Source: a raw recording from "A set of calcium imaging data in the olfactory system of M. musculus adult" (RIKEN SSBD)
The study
Two-photon calcium imaging in living mice of olfactory sensory neurons, their axon terminals in glomeruli, and mitral/tufted cells, comparing activity during nasal airflow and during odors at several dilutions.

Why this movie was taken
It is one trial of a concentration series that includes valeraldehyde dilutions, benzaldehyde and a blank. The mouse is tracheotomized; artificial sniffing runs at one cycle per 0.6 s (inferred). The odor is benzaldehyde 1:100 (inferred from the file label). GCaMP3 reports calcium in mitral/tufted cells, inferred to be dendrites in glomeruli; no structure is labelled and the mouse line is not given. Both panels show the same 501 x 24 µm strip, 0.66 µm per pixel. Top: fluorescence, fixed contrast, lightly smoothed. Bottom: dF/F against the mean of 48-53 s, 4 µm blur: black no change, red +30%, yellow +80%, white +150% or more, blue -25%, cyan -50%. There are 198 frames, 0.111 s apart, each the mean of 3 scans, covering 48.0-69.8 s of a 73 s recording. Stimulus times are not recorded; onset near 55 s is inferred from sampled trials of the series, and offset is unknown. Motion, bleaching and detector offset are uncorrected, so drift or focus shifts can appear as dF/F changes.

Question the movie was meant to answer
Does calcium in the strip change during the odor trial, and if so where, when and in which direction?

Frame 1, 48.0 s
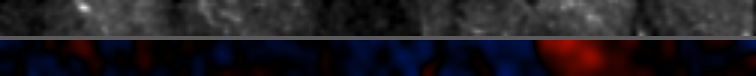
The strip most likely crosses several glomeruli of the olfactory bulb, where axons of sensory neurons expressing the same odorant receptor release glutamate onto the apical dendritic tufts of mitral and tufted cells. Periglomerular and short-axon cells shape that input through inhibition, so a glomerulus can be driven up or pushed below its resting activity. GCaMP3 brightens when calcium enters the dendrites during synaptic input and spiking, and it follows these events with a lag of a few hundred milliseconds. Because the mouse breathes through a tracheal tube, the artificial sniff alone sets nasal airflow, which in other work locks sensory-neuron and mitral/tufted activity to the sniff rhythm even without odor, at least partly through mechanosensation (PMC7378796). The trial asks what benzaldehyde adds to, or takes from, that airflow-driven activity.

Now, before the inferred odor onset, the tissue is at baseline but not silent. Brighter, finely textured neuropil patches, probably dendritic tufts, are separated by dimmer gaps. One patch about 50 µm wide, a plausible glomerulus or part of one, sits roughly 10–20% above its own pre-odor mean, while the others stay near theirs with weak, scattered deviations close to noise. Its cells are probably in a sniff-driven or spontaneous calcium transient; one frame cannot distinguish these, or exclude a small focus shift.

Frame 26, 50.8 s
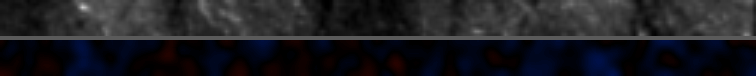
Mitral/tufted dendrites in the patch between the dim gap and the initially active one pulse with the artificial sniff. Their calcium peaks at about 48.2, 48.9, 49.4, 50.0 and 50.7 s, once per 0.6 s cycle, and swings by only about 5–11% from trough to peak. Since no odor should be present, airflow itself probably excites the sensory neurons of this glomerulus, as described elsewhere for sniff-locked activity in clean air (PMC7378796). The pulse near 48.9 s also reaches the dim gap, where calcium rises about 5–10%, so that tissue is probably innervated rather than empty, although its low resting fluorescence exaggerates dF/F.

The initially active patch behaves differently. Its dendrites let calcium fall to within a few percent of rest by 48.6 s, rise slightly around 48.8 s, and drift to slightly below rest by 50.3 s, without a clear pulse on each sniff. Neighbouring glomeruli thus probably differ in how strongly airflow drives them: one follows every cycle, while another fires occasional bursts whose timing airflow may still influence. Fine fibres keep their positions throughout, so tissue motion is unlikely to create the rhythm. By 50.8 s, the strip is near baseline.

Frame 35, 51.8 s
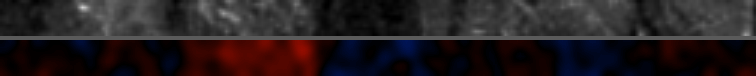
The dendrites of one glomerulus-like patch, about 85 µm wide and containing the bright looping fibres, take up calcium together. They are near rest at 51.5 s and average about 10% above their pre-odor mean at 51.8 s, locally up to 18%. The rise is strongest beside the neighbouring dim gap and stops sharply there, while the gap stays at or slightly below its own mean. The fibres hold their positions, and a confined rise argues against a strip-wide focus shift, though a local one is not excluded.

The shared rise and sharp edge fit mitral/tufted tufts driven by common input within one glomerulus. In other work, such cells are also coupled by chemical signals and by connexin 36 gap junctions (PMC12637039). Weak rises at 51.1–51.3 s, here and in nearby tissue, coincide with the next sniff: beyond the gap, the sniff-following patch pulses again at 51.1 and 51.8 s. The looping-fibre burst is larger than any pulse in its own tissue on the preceding sniffs, so its cells do not fire like this on every cycle. Since it precedes the inferred odor onset by about 3 s, it is probably spontaneous or occasionally triggered by a sniff.

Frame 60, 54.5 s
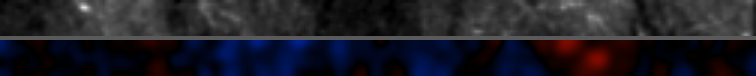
The dendrites in the looping-fibre glomerulus end their brief transient and then settle below their earlier resting calcium. They fall from about 10% above the pre-odor mean to near it by 52.2 s, and from 53.4 to 54.0 s they sit roughly 5–10% below it, still about 5% below at 54.5 s. Because this low spans more than one sniff, the tufts have probably lost some ongoing activity, perhaps through periglomerular inhibition. Earlier transients raise the reference mean slightly, and a small local focus change could contribute, although the fibres hold their positions.

Across the dim gap, the sniff-following patch keeps its rhythm. Its dendrites pulse at 52.4, 53.1, 53.6 and 54.2 s, the last two reaching about 6–8%, and sink to or below rest in between, so airflow is still driving it while the looping-fibre tufts stay low. The adjoining patch then rises on its own at 54.5 s, to about 6% overall and 15% at two bright fibre segments, so perhaps only some of its cells are active. These neighbours therefore follow the airflow differently; lateral inhibition between them is only a guess. The late rise slightly precedes the inferred odor onset, so it cannot be assigned to benzaldehyde.

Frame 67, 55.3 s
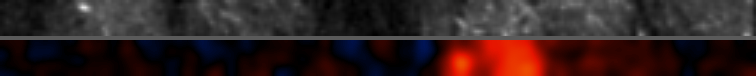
Mitral/tufted dendrites in one patch about 65 µm wide, probably a glomerulus and the one that had pulsed with every sniff, suddenly take up calcium together. They are near rest at 55.2 s, apart from a weak rise at the edge facing the wide dim gap, and reach roughly 30–40% above their pre-odor mean at 55.3 s. Such a fast, shared rise suggests a synchronous burst driven by common sensory input. The sharp edges and steady fibres argue against a focus shift. It starts when the next sniff pulse was due, about 0.5 s after the last one peaked at 54.9 s, but is already about three times as large as any earlier pulse here. Its timing also fits the inferred odor onset, so benzaldehyde probably adds to what airflow alone did; persistence or repetition would strengthen the case.

The adjoining patch with two bright fibre segments had its own brief burst at 55.0 s, about 14% on average and 20–25% at its foci, but it is back to about 7% at 55.3 s without a comparable jump. The looping-fibre glomerulus returns near baseline from 54.8 s, showing that its low was temporary.

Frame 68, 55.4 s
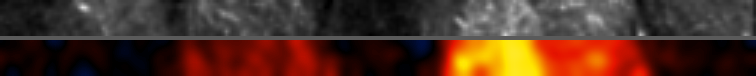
Benzaldehyde is now probably driving several glomeruli. The first-responding dendrites roughly double their calcium rise in one frame, from about 30–40% to 55–85% above the pre-odor mean, well past any earlier transient. A blank trial of the same strip shows rises of only about 15–20% at this moment, so airflow or the valve alone is an unlikely cause. The adjoining patch with two bright fibre segments jumps from about 7% to 25–45%, with a stronger focus, so it is driven too, only about 0.1 s later.

The looping-fibre glomerulus, across the wide dim gap, also rises to about 15%, just above its pre-odor burst. The gap and both outer patches stay near rest, which argues against a strip-wide focus shift.

The amplitude step between the two strongly active neighbours suggests separate glomeruli, whose receptors may differ in benzaldehyde sensitivity. Weaker input would bring tufts to threshold later; lateral excitation could also contribute. A shared sniff may synchronize these rises, so later cycles must show whether the response persists.

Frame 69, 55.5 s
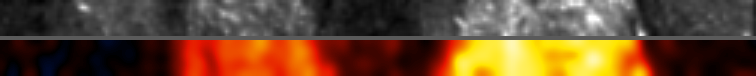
Benzaldehyde is now probably recruiting the looping-fibre glomerulus too. Its tufts jump from about 15% to 30–50% above their pre-odor mean, far exceeding their own earlier transient, and the rise is patchy across the glomerulus, as if its dendrites are not all equally driven.

Across the wide dim gap, the dendrites around the two bright fibre segments climb from 25–45% to roughly 60–110%, nearly matching the first responders, whose rise is slowing at about 75–115%. The amplitude step between these neighbours has thus largely vanished. It mostly reflected a delay of about one frame, so it is weaker evidence for different receptor sensitivity or for a glomerular border than I suggested.

The gap rises only slightly and the outer patches stay near rest, so the response remains selective and a strip-wide focus shift is unlikely. Staggered rises within about 0.3 s fit a shared sniff delivering odor to inputs with different latencies, though lateral excitation could contribute.

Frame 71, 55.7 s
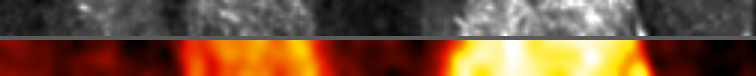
The odor-driven tufts are splitting in pace about 0.4 s into the response. The first responders still gain calcium, from about 95% to 120% above their pre-odor mean on average and up to about 145%. Their neighbour, which had caught up, levels off at about 110% from 55.6 s, patchy between 75 and 140%. The looping-fibre glomerulus does the same at about 35–70%. In all three patches calcium is highest in a few foci, probably where strongly driven dendrites lie. The looping-fibre glomerulus started later and rose less, which fits weaker sensory input or stronger periglomerular inhibition.

The plateau probably means that calcium entry is coming into balance with removal as the first odor-laden sniff's input wanes, although GCaMP3 smooths this timing.

The outer tissue beyond the looping-fibre glomerulus, near rest until 55.6 s, rises about 10% at 55.7 s. Its resting fluorescence is low and this is one frame, so late weak recruitment, scattered signal and noise remain possible. The opposite outer patch stays near rest, so the strong response remains selective.

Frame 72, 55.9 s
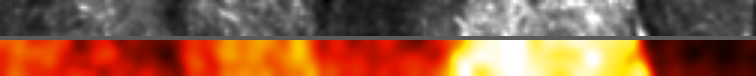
Calcium now rises in tissue that had barely joined the first wave, while the earlier responders change much less. Beyond the looping-fibre glomerulus, the outer neuropil climbs from about 10% to roughly 15–45% above its pre-odor mean, so its faint rise at 55.7 s was probably real recruitment. The wide dim gap also rises, from about 10% to 25–30%.

This comes about 0.6 s after the first response, so a second odor-laden sniff is probably bringing weakly driven dendrites to threshold. Slow sensory input or lateral excitation could produce the same delay. Scattered light from the bright tufts cannot easily explain a threefold jump while those tufts barely change, the first responders moving from about 120% to 135%, their neighbour staying near 110% and the looping-fibre tufts near 50%. Low resting fluorescence exaggerates these rises, but the narrow gap between the looping-fibre glomerulus and the outer neuropil stays below 10%, as does the opposite outer patch, which argues against a strip-wide offset or focus shift.

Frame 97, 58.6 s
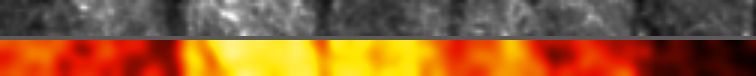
Each sniff now drives a separate calcium pulse in most of the responding glomeruli, on top of a sustained rise. Outer neuropil beyond the looping fibres swings between about 30% and 60% above its pre-odor mean, peaking at 56.5, 57.2, 57.7 and 58.4 s. The wide dim "gap" reaches about 100% by 56.6 s and dips to about 60–70% between sniffs; it ends at narrow dark seams, so it is probably a glomerulus with low resting fluorescence. Looping-fibre tufts pulse more shallowly between about 70% and 110%. Inhaled odor probably renews receptor-neuron input on every cycle, before calcium and GCaMP3 recover. The peaks are staggered: the first responder leads, outer neuropil follows by about 0.1 s, and the dim and looping-fibre glomeruli by about 0.2 s, so each keeps its own sniff phase.

Slow time courses differ too. The patch beside the quiet outer tissue surges past 150% around 56.3 s, then collapses to about 70% by 57.3 s and 25–35% from 57.7 s. Its neighbour, the first responder, pulses around a slow decline, with peaks of about 115% at 57.6 s and 90% at 58.3 s, reaching 50% at 58.6 s. The sharp boundary between them restores the case for separate glomeruli, which I had weakened. Because activity persists elsewhere, odor removal alone cannot explain the early collapse; receptor-neuron adaptation or periglomerular inhibition probably contributes.

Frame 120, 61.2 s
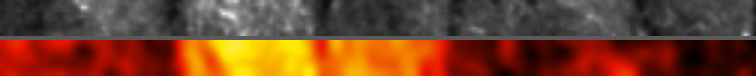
The looping-fibre and dim glomeruli keep pulsing with every sniff on a sustained calcium rise, while the two first-driven glomeruli fade. Looping-fibre tufts peak at 59.2, 59.7, 60.3 and 61.0 s, sliding from about 90% to 80% above the pre-odor mean, with troughs of about 60–75%. Dim-glomerulus dendrites peak at nearly the same times, falling from about 90% to 75% with troughs near 50–60%. Outer neuropil beyond the looping fibres peaks about 0.1–0.2 s earlier, its pulses shrinking from about 55% to 40%. The spacing of about 0.6 s matches the artificial sniff, so each cycle still brings effective odor to these inputs.

The first responder also keeps the rhythm, but on a steep decline: its peaks drop from about 50% at 59.5 s to 40, 25 and finally about 10% by 61.2 s. Its pulses persist as they shrink, so its sensory input is probably weakening and not simply being shut off by inhibition. Its early-collapsing neighbour retains about 15–25% with hardly any rhythm, so little sniff-locked drive reaches its dendrites now. Adaptation or inhibition could end these responses while the others persist; waning odor could do so too if the persistent glomeruli are more sensitive.

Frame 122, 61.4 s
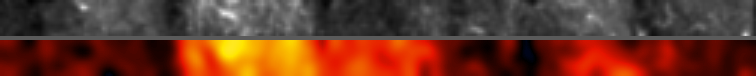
Calcium is draining from the glomeruli that had been pulsing, as clearance outpaces entry. Dim-glomerulus dendrites fall steadily from about 50% to 25–40% above their pre-odor mean. Outer neuropil beyond the looping fibres drops from about 20% to 5–15%. It peaked last at 60.7 s and was due again near 61.3 s, but no rise comes, so the sniff no longer brings effective odor input to it. Looping-fibre tufts lose least, easing from about 70% to 40–75%. Their own next pulse is due only near 61.5 s, so they probably still carry calcium from the previous sniff or began with the largest load.

A missed pulse in the outer neuropil, together with the continuing fall in the dim glomerulus, favours waning odor over an ordinary pause between sniffs; a rebound in the looping-fibre tufts would argue against that.

The early-collapsing glomerulus slightly gains, to about 15–35%, while its slower-fading neighbour, the first responder, gives a last small pulse of about 12% at 61.3 s and eases to about 5%. With fibres steady, these opposite behaviours argue against a strip-wide focus shift.

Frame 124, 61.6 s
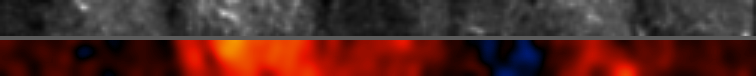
Calcium keeps draining from the still-active glomeruli, now well past their earlier troughs, so the odor-driven input is probably gone or much weaker and not just pausing between sniffs. Looping-fibre tufts fall from about 40–75% to 25–45% above their pre-odor mean, below their 60–75% lows of the preceding seconds, and at a time when a sniff pulse was due near 61.5 s. Dim-glomerulus dendrites halve to about 10–20%, and the outer neuropil beyond the looping fibres is almost at rest. A steady fall over 0.2 s fits calcium clearance with little new entry, smoothed by GCaMP3.

The slower-fading patch, the first responder, now dips below its own baseline: small low spots grow frame by frame to about 5–10% under the pre-odor mean. Its cells have probably lost some ongoing activity, perhaps through periglomerular inhibition or a post-excitatory pause. Before the odor this patch swung by a similar amount below its mean between sniffs, so the low is not yet exceptional. The early-collapsing neighbour stays at about 10–25%, so a strip-wide focus shift is unlikely, though a local one is not excluded.

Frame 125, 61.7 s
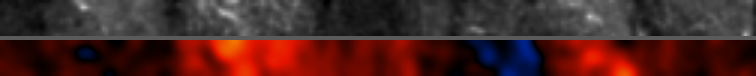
The odor-driven glomeruli keep losing calcium through the time when another pulse was due, which strengthens the case that their input is waning. The looping-fibre tufts had peaked about every 0.6 s, last at about 61.0 s, so the next peak was due near 61.5–61.6 s. Instead they fall again, from about 25–45% to 15–35% above their pre-odor mean. The side facing the dim glomerulus is lower, while dendrites around the loops stay highest, probably because they were driven hardest. Dim-glomerulus dendrites ease to about 5–15%. A whole missed sniff pulse fits odor ending; receptor-neuron adaptation is less likely, because pulse size had declined only slowly before.

The slower-fading patch keeps its low, slightly extended and now about 5–12% below baseline, so its suppression is more than single-frame noise. Its early-collapsing neighbour still holds about 10–30%, so the decline is not uniform across the strip.

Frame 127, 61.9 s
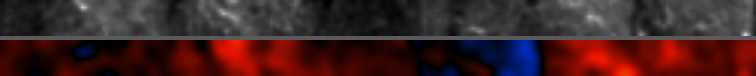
The looping-fibre and dim glomeruli still get no new pulse and keep returning toward rest, which further favours the end of effective odor input over a pause between sniffs. Looping-fibre tufts slip from about 15–35% to 5–25% above their pre-odor mean, with the side facing the dim glomerulus falling first and dendrites around the loops still highest, near 30%. Dim-glomerulus dendrites settle to about 5%. The decline is now slowing, as expected when clearance has removed most of the extra calcium.

The outer tissue beyond the early-collapsing glomerulus does the opposite. It brightens from about 7% to 15% on average, locally 20–25%, after a similar small rise at 61.4 s, about one sniff earlier. Airflow therefore probably continues, so the silence elsewhere is not a stopped sniff. This tissue may be newly released from inhibition or answering airflow or residual odor.

The slower-fading patch deepens its suppression to about 10–15% below baseline at its core, on the side of the early-collapsing glomerulus. The edge with that neighbour, which holds about 10–30%, stays sharp, so the low respects a probable glomerular border. Periglomerular inhibition, loss of sensory drive or a post-excitatory pause would fit this better than a strip-wide focus shift.

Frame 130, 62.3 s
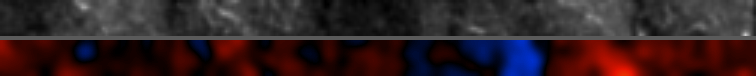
The looping-fibre and dim glomeruli have nearly finished returning to rest, and more than a sniff cycle has now passed without a new pulse, so the odor-driven input has probably ended or fallen below threshold. Looping-fibre tufts drop from about 5–25% to within 10% of their pre-odor mean, with the dendrites around the loops clearing last. Dim-glomerulus dendrites sit within about 10% of theirs, with small spots just below it. Odor removal is the simplest explanation for this shared return, though adaptation could contribute.

The slower-fading patch stays suppressed, now about 15–20% below baseline at its core. It also no longer shows the small pulses that airflow gave it on every sniff before the odor, so it has probably lost airflow-driven activity as well as odor drive. Sensory-neuron adaptation, inhibition or a post-excitatory pause could each do this. The early-collapsing neighbour eases to about 5–25%, and the border between them remains sharp.

The outer tissue beyond that neighbour falls from about 15% at 62.1 s to 8%, completing another pulse one sniff after that of 61.4 s, so airflow-locked input still reaches the bulb.

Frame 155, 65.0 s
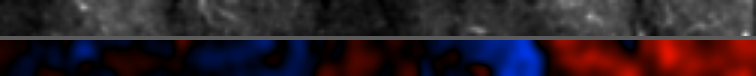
The excitatory odor response is over, but the first responder has lost its answer to airflow. Before the odor its dendrites pulsed by about 9% on every sniff; now calcium stays flat, within about 1%, while its core sits 15–20% below baseline. Lost pulses together with a low mean favour a real loss of sniff-driven activity, through adapted sensory neurons or lasting inhibition, over a brief post-burst pause. In a blank trial of the same strip, this patch pulses throughout.

Airflow itself continues, because the outer tissue beyond the early-collapsing glomerulus now pulses at 62.6, 63.2, 63.8, 64.4 and 65.0 s, swinging between about 8 and 18% above its mean. It hardly pulsed before the odor, so it has gained sniff-locked drive. Release from inhibition or residual odor are guesses. The early-collapsing glomerulus sinks near rest at about 64.1 s, then regains about 13%. The looping-fibre tufts undershoot by only about 5%.

Fibres have moved by less than about 1 µm since baseline, and a bright spot in the outer neuropil beyond the looping fibres has dimmed by 10–20%. Slight drift may therefore add to the offsets, but it would not remove one patch's rhythm while another's grows.

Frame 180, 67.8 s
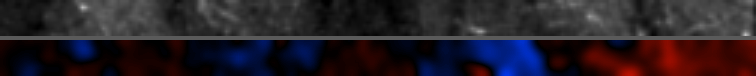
The early-collapsing glomerulus fires another burst, showing that its dendrites have regained excitability after the odor response. A focus around its bright fibre begins to rise at 66.4 s. By 66.9 s the whole patch has joined, at about 15–40% above its pre-odor mean and about 50% at that focus. It falls back to about 10% by 67.4 s and is mostly near rest by 67.8 s, except for weak remaining foci. The peak follows the outer tissue's sniff pulse by about 0.1 s, so airflow may have set its timing. With no similar burst on the surrounding sniffs, it resembles the occasional pre-odor bursts, not renewed odor drive; a blank trial shows bursts of this size here too.

The burst stops at the border with the slower-fading patch, whose core stays 15–20% below baseline, still without sniff pulses and without visibly deepening, so these neighbours show no obvious moment-to-moment coupling. That suppression now spans about 6 s. A bright spot beside its fibre has grown, which hints at slight local drift that could contribute to the depth. The looping-fibre tufts also stay about 5% low, and the outer tissue keeps pulsing on each sniff, between about 8 and 20%.

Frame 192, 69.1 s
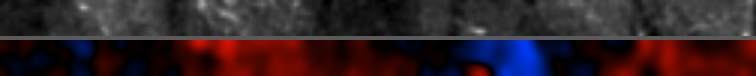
The looping-fibre glomerulus ends its mild undershoot and fires a new burst, so its dendrites have also regained excitability. Its tufts hover near rest until 68.5 s and rise weakly around the loops at 68.7–68.9 s. By 69.1 s nearly the whole glomerulus has joined, at about 13% above its pre-odor mean on average and up to 25% near the loops. The size resembles its 51.8 s event, but that rise was strongest facing the dim glomerulus, so a different subset of dendrites may lead now. Coming about 2 s after the early-collapsing neighbour's burst, it again looks spontaneous or sniff-triggered, not renewed odor drive; a blank trial shows similar bursts in this glomerulus. Fibres hold their positions, and the recovery argues that the earlier low was not simply bleaching.

The burst stops sharply at the outer neuropil, while the dim glomerulus stays only about 5% high. The core of the slower-fading patch remains 15–20% below baseline and shows no sniff pulses, now for over 7 s. Lost airflow drive through adaptation or lasting inhibition fits both features; local drift could add to the low mean. The early-collapsing glomerulus is mostly at rest.

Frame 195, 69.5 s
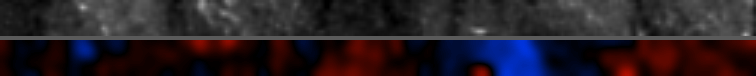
The looping-fibre glomerulus ends its burst within about 0.4 s, as calcium clearance overtakes entry. Its tufts fall from about 13% above their pre-odor mean at 69.1 s to about 3% by 69.5 s, with the steepest loss after 69.2 s. The dendrites by the loops, which rose first, are also the last to clear, still up to about 15%. They lagged in the post-odor decline too, so they probably receive stronger drive or clear calcium more slowly. Such a brief event, about one sniff cycle from rise to fall, fits a short synchronous burst followed by GCaMP3's own decay, not renewed odor input.

The dim glomerulus stays about 5% high while its neighbour empties, so the two again look partly independent, although its low resting fluorescence makes this close to noise. The slower-fading patch remains 15–20% below baseline at its core and still flat through every sniff. The early-collapsing glomerulus is near rest, and the outer tissue beyond it eases from about 11% to 7%, the low phase of its sniff rhythm, which is weaker than it was a few seconds ago.

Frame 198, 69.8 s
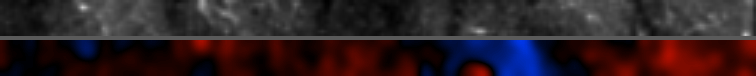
Tissue beyond the early-collapsing glomerulus begins another sniff pulse as the record ends. Over three frames its calcium rises from about 8% to 12% above its pre-odor mean, while the early-collapsing glomerulus stays mostly near rest. The rise follows the low at 69.5 s and continues the 0.6 s rhythm this tissue has shown since shortly after the odor response, so airflow probably still drives it. The looping-fibre glomerulus shows only a faint rise to about 5%, too little to call a new burst.

The slower-fading patch stays about 15–20% below baseline at its core and still does not pulse, now for roughly 8 s, so its recovery is never seen. Lost airflow drive, through adapted sensory neurons or lasting inhibition, explains both the low mean and the missing rhythm; the bright spot beside its fibre still hints at slight motion or focus change, which could add to the low mean. In a blank trial of the same strip, this patch pulses to the end and does not fall, so the loss probably follows the odor response. Overall, odor excitation was transient, pulsed with the sniff and staggered between glomeruli, and occasional bursts returned in other glomeruli while this one stayed silent.

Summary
Each glomerulus gathers sensory axons carrying one odorant receptor, which excite mitral/tufted dendrites while periglomerular cells provide inhibition. GCaMP3 reports the resulting dendritic calcium, with a lag. Before the inferred onset, the patch facing the dim glomerulus pulsed by about 9% on every 0.6 s sniff, probably driven by airflow, which locks bulb activity in other work (PMC7378796). Other probable glomeruli fired occasional bursts of about 10–20% (48.0, 51.8, 55.0 s).

At 55.3 s the airflow-driven patch rose first, followed within about 0.2 s by its neighbour and the looping-fibre glomerulus. The dim glomerulus and outer neuropil joined from 55.9 s. Most then pulsed with each sniff, each at its own phase. The neighbour passed 150% near 56.3 s, then collapsed by 57.7 s. The first responder's pulses shrank to about 10% by 61.2 s. The looping-fibre, dim and outer glomeruli pulsed on a sustained rise until about 61 s and were close to rest by 62.3 s, probably because odor ended. Single-glomerulus bursts returned at 66.9 and 69.1 s, while the first responder stayed low and no longer pulsed.

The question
Yes, calcium changes during the trial, and the movie shows clearly where, when and in which direction. At 55.4 s two adjoining patches rise strongly and the looping-fibre glomerulus weakly, while other tissue stays near rest. At 61.2 s activity has shifted to the looping-fibre and dim glomeruli. By 62.3 s excitation is nearly over and the core of the first responder is about 15–20% below baseline, where it remains at 69.8 s. The size, sniff rhythm and sharp borders of the rises make movement an unlikely cause; tissue shifted by less than about 1 µm in most of the strip. A blank trial of the same strip never exceeds about 30% in any patch, so benzaldehyde probably causes the large rises, although stimulus times are inferred and this is one trial. The far outer tissue is an exception: its rise of about 5–10% during the odor is not larger than in the blank.

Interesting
1. The first responder loses its airflow response after the odor: its pulses drop from about 9% to under 1%, and its core falls 15–20% below baseline to the end. In the blank it pulses throughout. After valeraldehyde 1:100, which also excites it strongly, pulses and baseline drop too and partly recover within about 8 s. I am fairly confident of the loss, less of its depth, since slight local drift could contribute. Adapted sensory neurons would explain why odor and airflow drive fail together; lasting inhibition is the alternative. Imaging axon terminals and blocking GABA receptors would separate them.

2. Adjoining patches rise almost together but decline differently: one collapses by 57.7 s and hardly pulses, while the other still pulses near 100%. I am confident of the difference. Receptor-neuron adaptation or local inhibition could explain it. Imaging axon terminals and dendrites together would test this, because adaptation should already appear in the terminals.

3. Sniff pulses keep a different phase in each glomerulus: the first responder leads and the looping-fibre glomerulus follows by about 0.2 s. After the odor, the far outer tissue gains pulses of about 8%. Timing may help encode odor, but this movie cannot test that. Recording airflow and changing the sniff rate would show which phases are fixed by airflow and which by odor.

